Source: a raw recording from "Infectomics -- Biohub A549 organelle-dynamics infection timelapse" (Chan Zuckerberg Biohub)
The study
Live A549 human lung adenocarcinoma cells carrying fluorescent reporters are filmed over time on Mantis, a combined label-free and light-sheet microscope, to follow organelles with and without flavivirus infection. With this marker the archive holds 6 uninfected fields (well C2) and 30 labelled dengue virus, MOI 5 (C3, C4, D2, D3, D4).

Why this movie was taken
It is one field of that collection, labelled dengue, MOI 5; nobody chose it for what it shows. Left: fluorescence, green = SEC61B (endoplasmic reticulum), magenta = pAL40 (viral infection reporter). From general knowledge, not the record, such sensors are ER-anchored and move into the nucleus once the viral protease cuts them. Right: label-free phase of the same field, one plane. 67 frames, 30 min apart, 3 to 36 h after infection (taking the archive's hours post perturbation as the first frame); 0.227 µm per pixel. Fluorescence is a projection that may not span the cells' depth, shown at fixed contrast with gamma 0.7; bright parts can saturate. Bleaching, drift and focus are uncorrected. Row C wells look unlike row D whatever their label, so an unrecorded treatment is possible.

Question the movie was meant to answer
Do the ER, the infection reporter's level and location, and cell shape, number or survival change over these hours, and in which cells?

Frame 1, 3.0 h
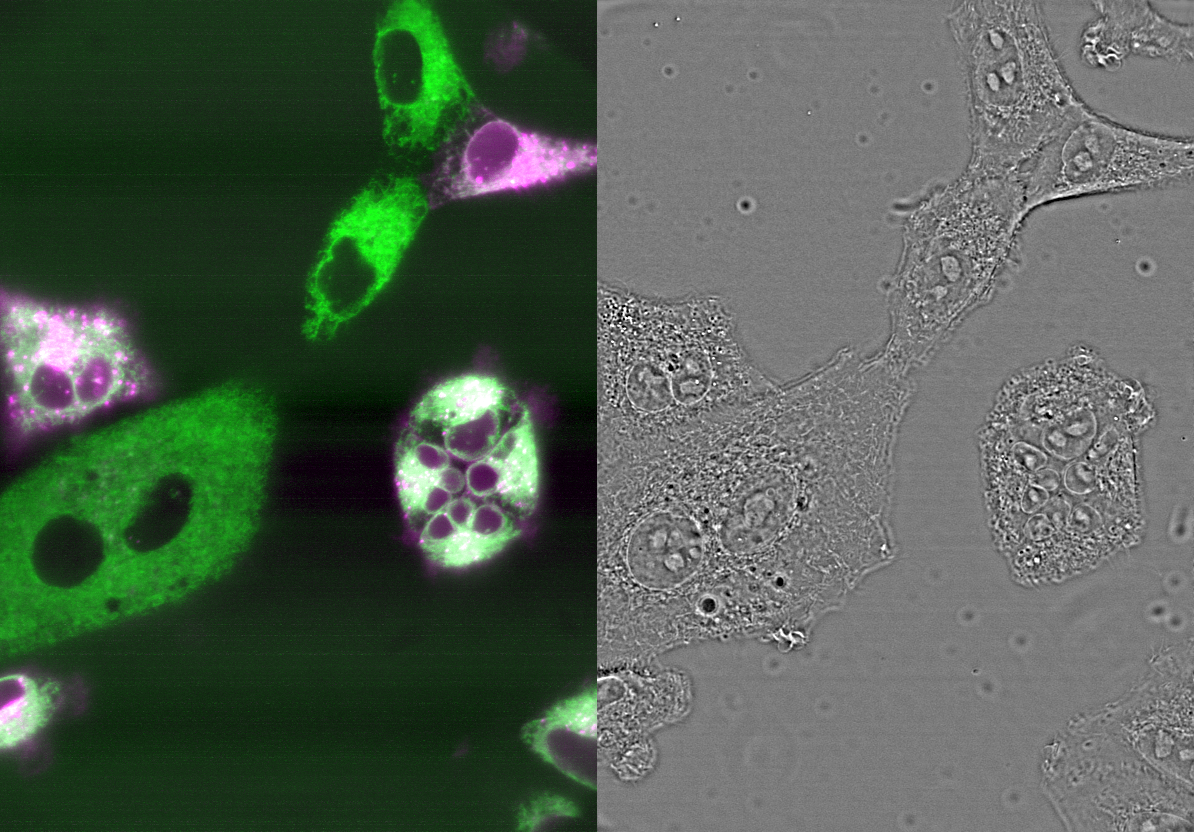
These A549 cells are at the start of a possible dengue infection. SEC61B, a subunit of the ER translocon, marks the membrane system where dengue is known to translate its polyprotein and build replication compartments. pAL40 is probably an ER-anchored sensor that the viral protease releases into the nucleus, so the movie can test whether ER remodelling and cleavage appear in the same cells. With a comparable sensor, nuclear translocation began about 8 h after infection (PMC9640912).

At 3 h most cells are spread and attached, with intact nuclei and clear nucleoli in phase. Two neighbouring cells keep a normal-looking ER: a dense perinuclear mass, a nuclear-envelope rim and a lacy peripheral network. SEC61B looks diffuse in the large binucleate cell, perhaps because its thin ER is unresolved or the reporter is expressed differently.

pAL40 varies sharply between cells. It is near background in those three, but overlaps the ER and forms puncta in the spindle-shaped cell, a smaller binucleate cell and a compact body with many nuclei of unequal size. Most of their nuclei hold a fifth to a third of the nearly saturated cytoplasmic signal; one nucleus of the smaller binucleate cell holds about 60%. So soon after infection, this is more likely baseline leakage, out-of-focus light or uneven expression than cleavage; later rises within a cell will be more informative. Cells lacking pAL40 cannot report infection. The compact body may be one multinucleate cell or several pressed together.

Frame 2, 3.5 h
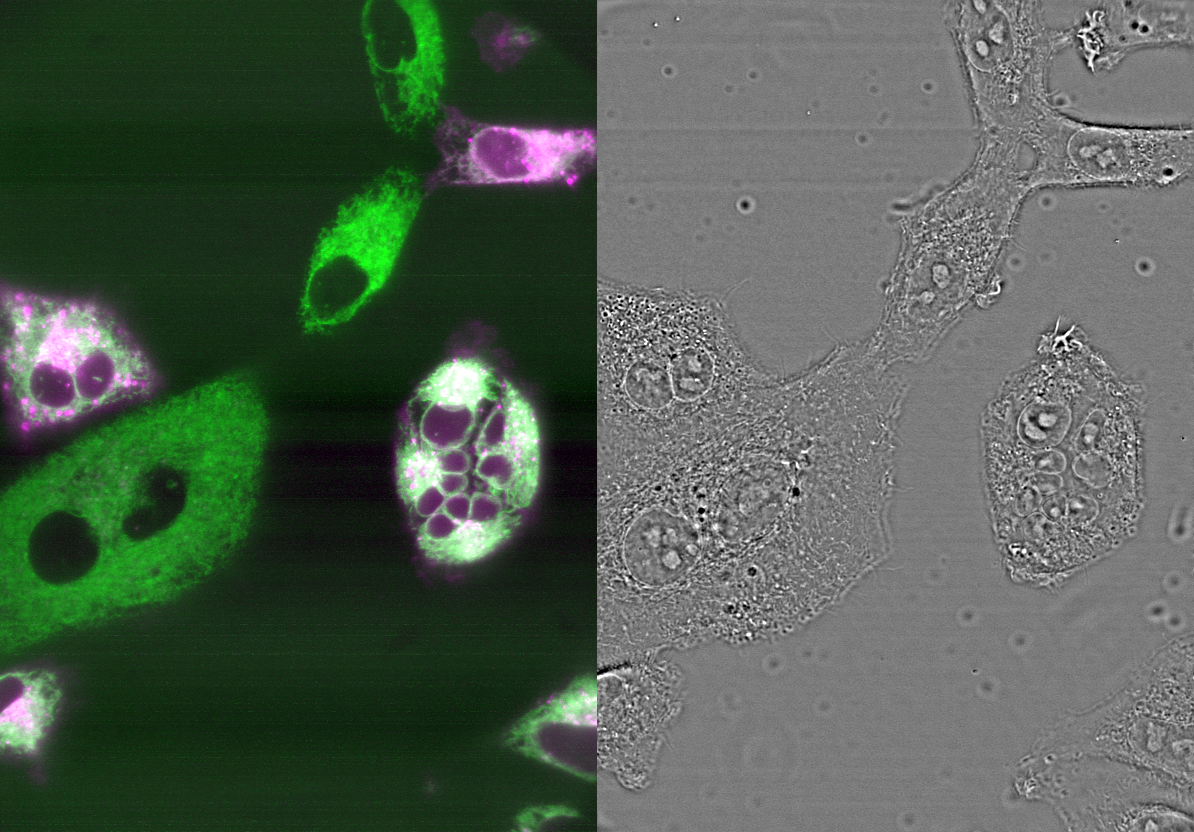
These cells are still in ordinary motion and remodelling, with no sign yet that the viral protease has released the reporter. pAL40 does not rise in the nuclei of the spindle-shaped cell, the smaller binucleate cell or the compact body. In the binucleate cell the brighter nucleus now looks more like its partner, which favours overlying cytoplasm or focus over cleavage as the source of that earlier difference.

The spindle-shaped cell broadens at the end touching its neighbours, where pAL40 traces a lacy network and a nuclear rim. This supports ER anchoring of the intact sensor; its bright puncta may be aggregates or lysosomal material.

In the compact body the nuclei shift and change outline within 30 minutes, and the SEC61B-rich ER regroups around them. An ER-poor seam now runs between two SEC61B-rich masses, so this is probably a group of cells pressed together. Cytoskeletal forces probably move the nuclei, though a change in focal level could contribute. A ruffle-like protrusion at its tip suggests an active edge. The other ER networks remain reticular, and no cell is seen to die or divide.

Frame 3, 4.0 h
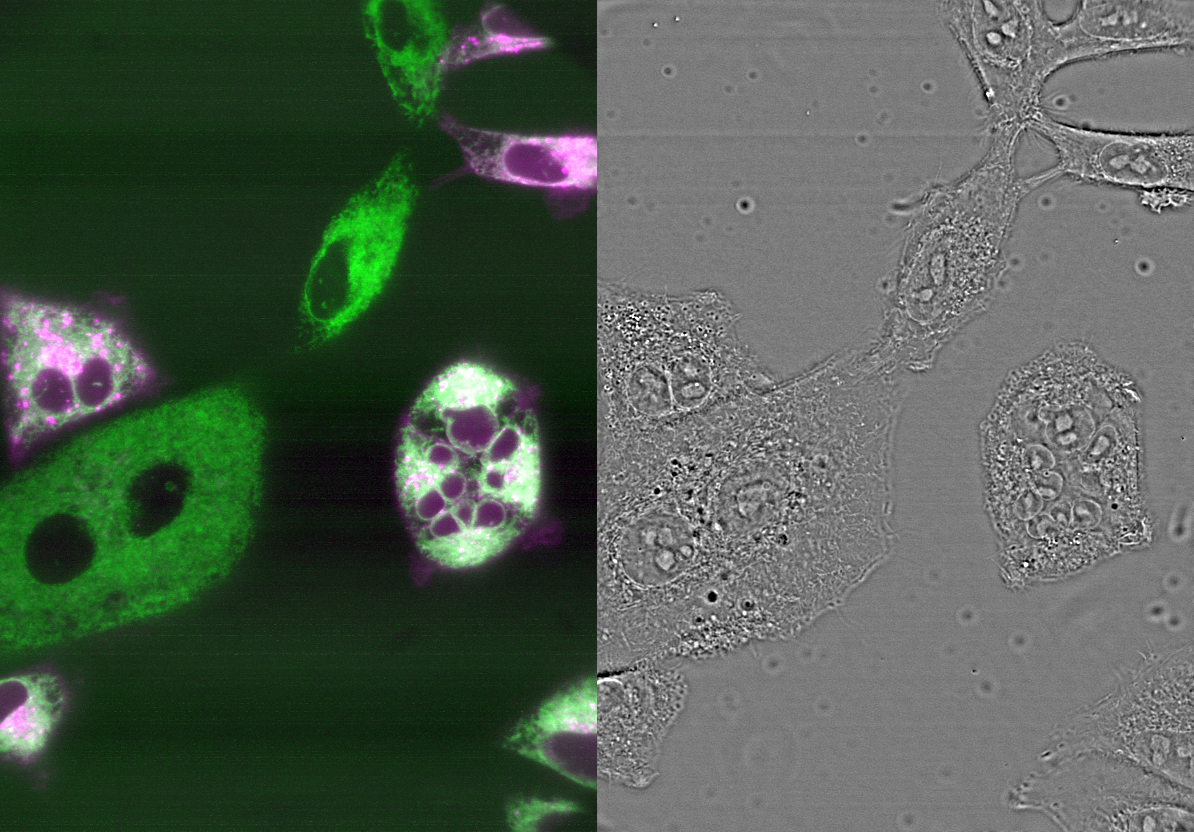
The cells are changing their edges and contacts, still with no clear nuclear rise in pAL40 to indicate viral protease activity. The cell that showed only a ruffle at 3.5 h has extended to join the upper SEC61B-bright cell, while the spindle-shaped cell's nucleus shifts away from the junction, leaving thin strands to its neighbour. The compact group loses its tip ruffle and forms others along its side, so its active edges are short-lived, probably through local actin turnover.

These ruffles contain faint pAL40 but almost no SEC61B. Some pAL40 is therefore probably soluble or at the plasma membrane, which qualifies the earlier ER-anchoring reading and offers a non-viral source for the moderate nuclear signal.

The lower SEC61B-bright cell narrows along with its nucleus, its ER staying reticular; small SEC61B spots over the nucleus may be envelope infoldings. The group's nuclei rearrange again, the largest now indented, consistent with continuing mechanical forces.

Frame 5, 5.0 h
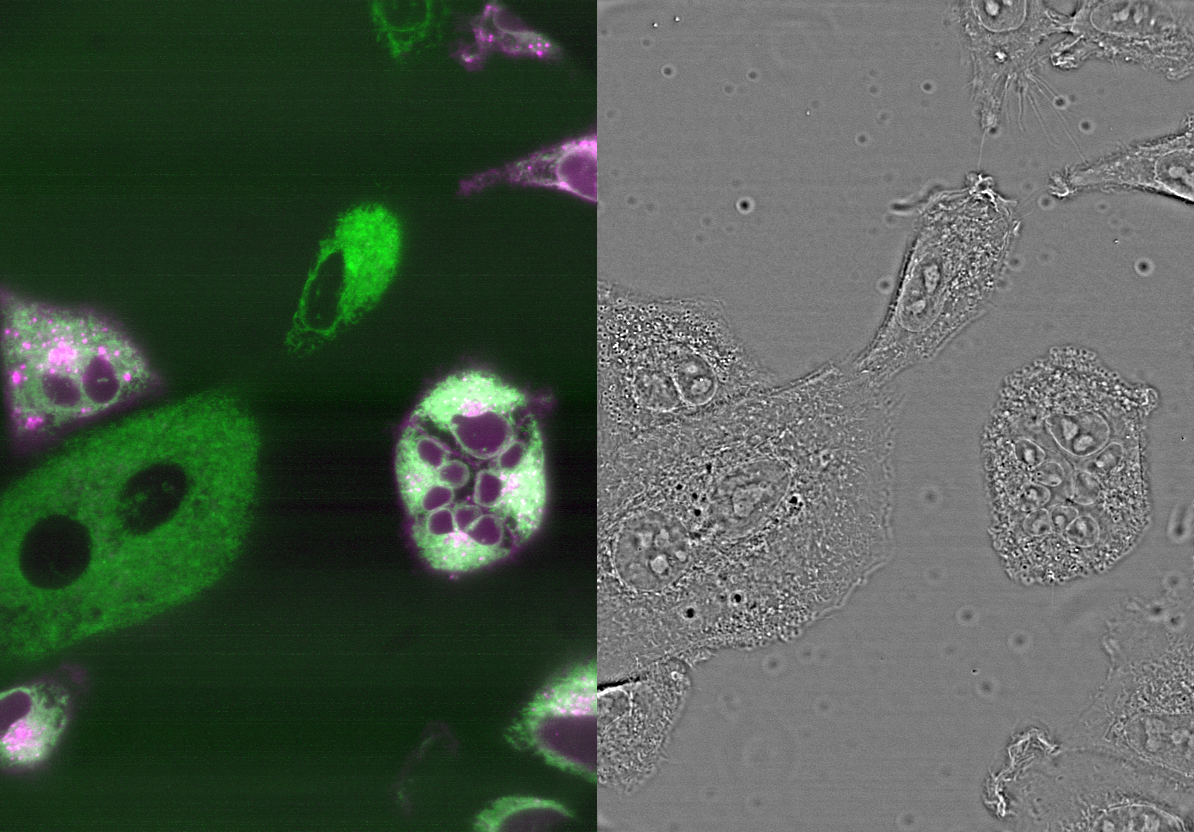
The cells around the upper junction are pulling apart, most likely because contractile tension exceeds the strength of their adhesions. By 4.5 h their contacts have thinned to narrow tethers, one carrying pAL40 from the spindle-shaped cell. By 5.0 h that tether is gone, the upper SEC61B-bright cell has withdrawn, leaving a fan of retraction fibres, and at most a fine strand still links it to the lower one.

The lower cell stays attached to the large binucleate cell. Its freed arm shortens into a blunt end with a ruffle at its tip, and its ER recoils with it, packing into that end while staying fine and lacy around the nucleus. Retraction explains this compaction without viral remodelling.

New ruffles on the spindle-shaped cell and on a cell at the lower edge carry pAL40 with little SEC61B, supporting a pool outside the ER. The compact group's nuclei shift again, but nuclear pAL40 shows no clear rise in any cell, so protease activity remains undetected.

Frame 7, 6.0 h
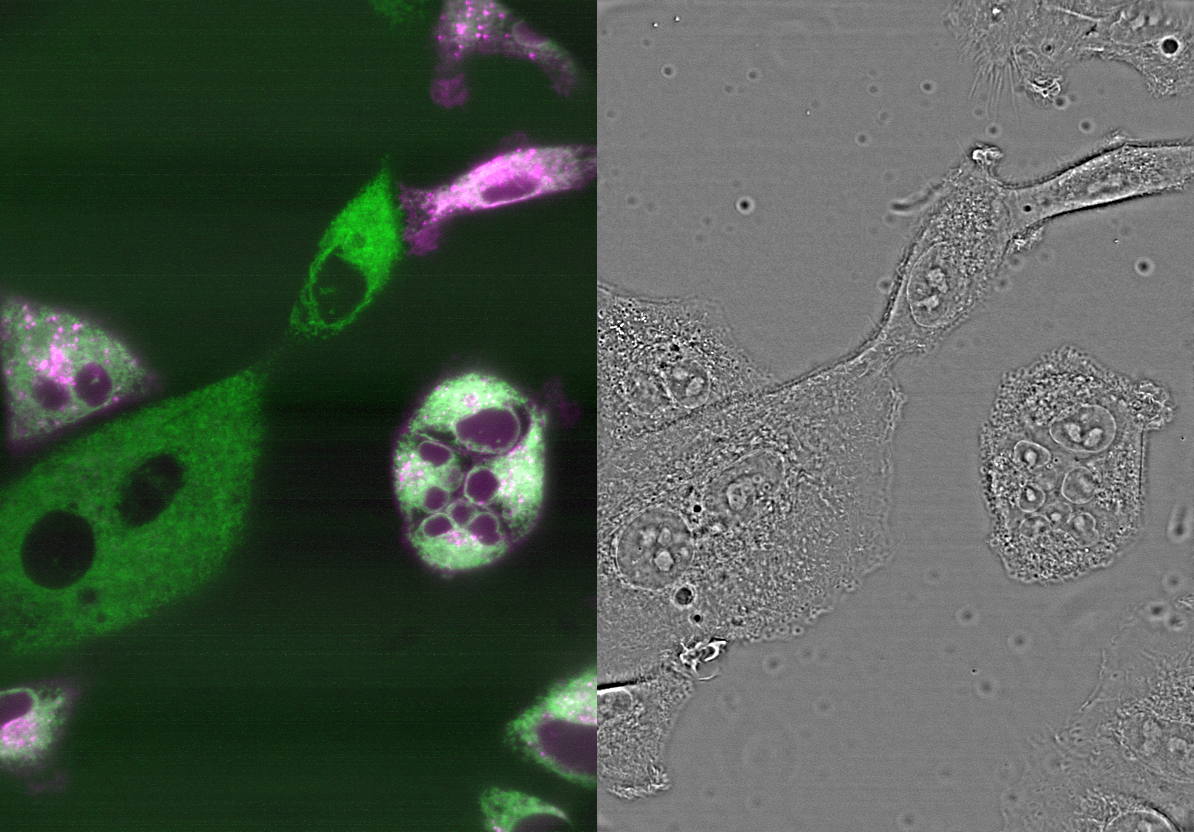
The spindle-shaped cell re-forms the contact it had lost. By 5.5 h it is advancing behind a ruffling front, and by 6.0 h that front meets the lower SEC61B-bright cell, so the earlier separation was reversible cell motility, not failing adhesion. The front again carries pAL40 with little SEC61B. Cytoplasmic pAL40 brightens as the cell narrows, probably because it thickens, though new synthesis could add; its nucleus remains darker than the cytoplasm, so this is not evidence of cleavage.

In the lower cell, the packed ER spreads into a pointed arm and the nucleus rounds, supporting mechanical compaction over viral remodelling. The last strand to the upper cell is gone.

The large binucleate cell again shows a large phase-visible vacuole that excludes SEC61B, like one present at 3.0 h, and a ruffle is active beside it. It is possibly a macropinosome formed by ruffling, although none was seen closing. In the compact group the largest nucleus elongates as the others regroup, without a clear nuclear pAL40 rise.

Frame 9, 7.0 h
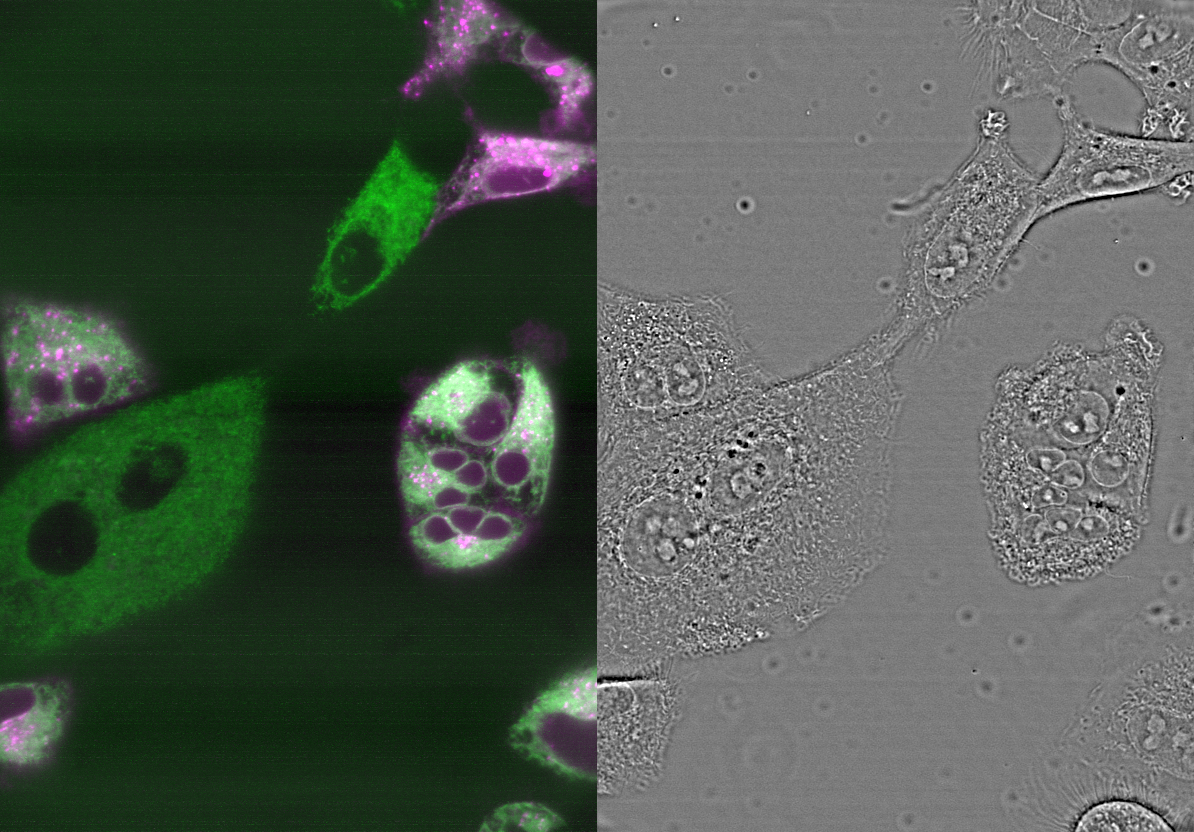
A cell at the lower field edge has rounded up, leaving a fan of retraction fibres where it was spread at 6.0 h. Its SEC61B pattern has gone from ER around a dark nucleus to mottled signal. This probably marks entry into mitosis, but the cell is cut by the edge, so early death or detachment remains possible.

The spindle-shaped cell keeps its contact with the lower SEC61B-bright cell and adds another: it ruffles on its upper side at 6.5 h, then bridges to the pAL40-positive cell above. As it broadens, its cytoplasmic pAL40 dims, supporting thickness over synthesis for the earlier brightening. The lower SEC61B-bright cell shifts toward this junction, and ER withdraws from its tail although a phase-visible tether persists.

The binucleate cell's vacuole shrinks and is gone by 7.0 h, as a maturing macropinosome could. In the compact group, the nuclei regroup again, and an ER-poor seam deepens beside the largest one. Nuclear pAL40 still shows no clear rise.

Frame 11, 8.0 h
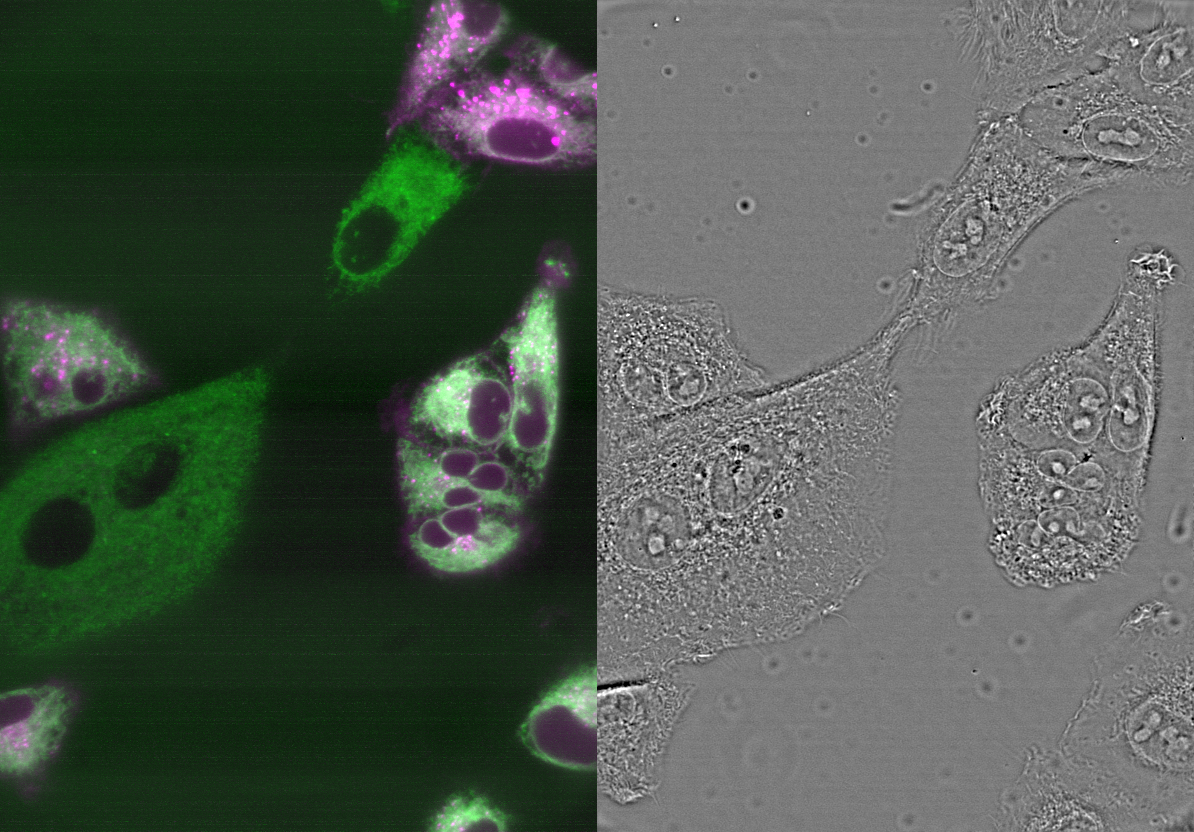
One cell of the compact group polarises and extends: a tip ruffle now leads a tapered arm, ER fills the arm behind it, and its own nucleus moves up and elongates beside the largest one. An ER-poor seam separates this SEC61B-rich body from its neighbour. At 8.0 h SEC61B spots lie within the pAL40-positive tip ruffle, so ER can reach this front, probably along microtubules, after the actin-driven edge has advanced.

At the upper junction, the spindle-shaped cell ruffles into the gap at 7.5 h and has broadened to close most of it by 8.0 h. The lower SEC61B-bright cell loses its tip ruffle as it meets these neighbours, as contact inhibition would predict. pAL40 puncta gather beside the spindle-shaped cell's nucleus and look larger, possibly through clustering or fusion of endolysosomes. The nucleus rounds out but stays darker than the cytoplasm, so cleavage remains undetected.

The rounded lower-edge cell has respread by 7.5 h and shows a dark nucleus at 8.0 h. This argues against death or detachment; mitotic exit fits, but no sister cell is visible and transient rounding remains possible.

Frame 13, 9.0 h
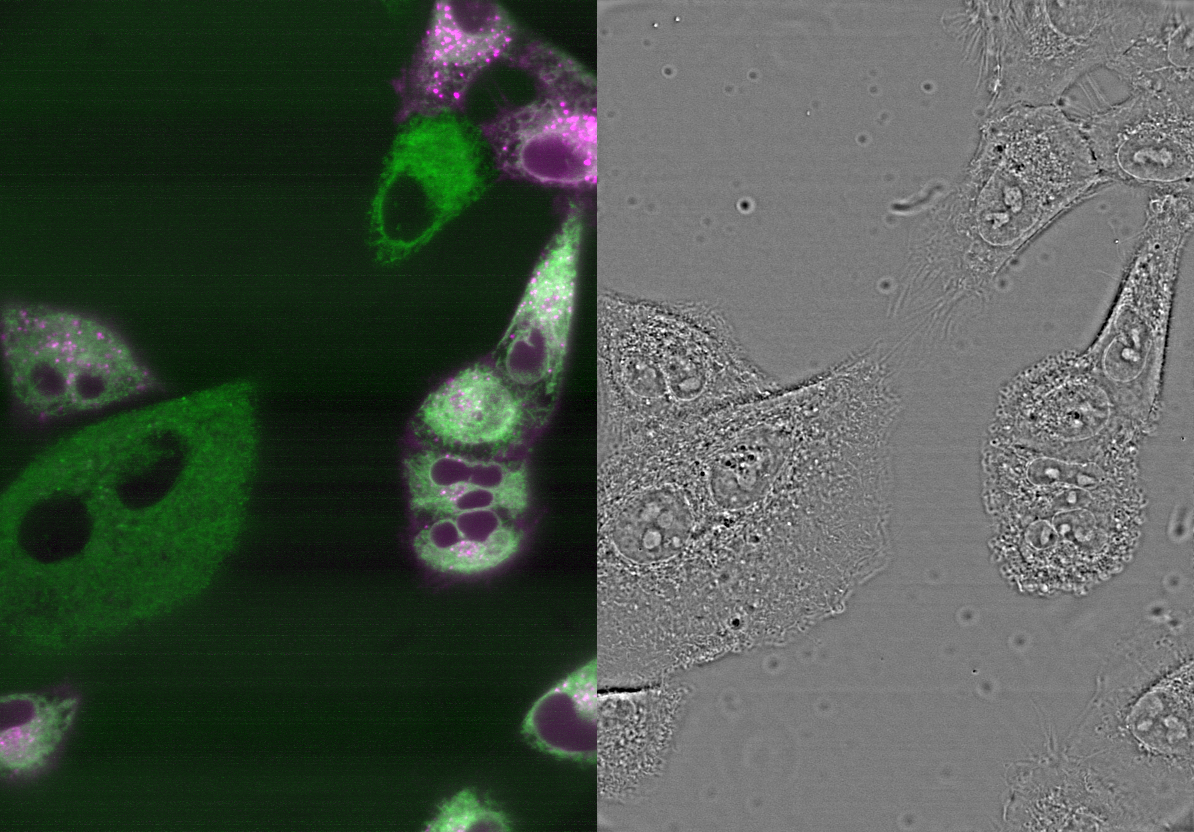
The tight group resolves into at least three cells. By 9.0 h SEC61B forms three bodies separated by ER-poor gaps, and only the lowest clearly keeps several small nuclei; failed division need explain only that one. The uppermost stretches toward the spindle-shaped cell, its tip ruffle shrinking as it nears that cell's edge. Its nucleus has a SEC61B-lined indentation, suggesting a fold in the envelope. In the middle cell ER covers the nucleus, but phase still shows its outline and nucleoli, so a change in height or focus is likelier than mitosis.

The lower SEC61B-bright cell detaches from the large binucleate cell: their bridge thins at 8.5 h and is gone by 9.0 h, leaving retraction fibres on both sides. Its rear probably lost adhesion as it moved toward its upper neighbours, where a gap crossed by fine strands has also opened. pAL40 shows no convincing nuclear release.

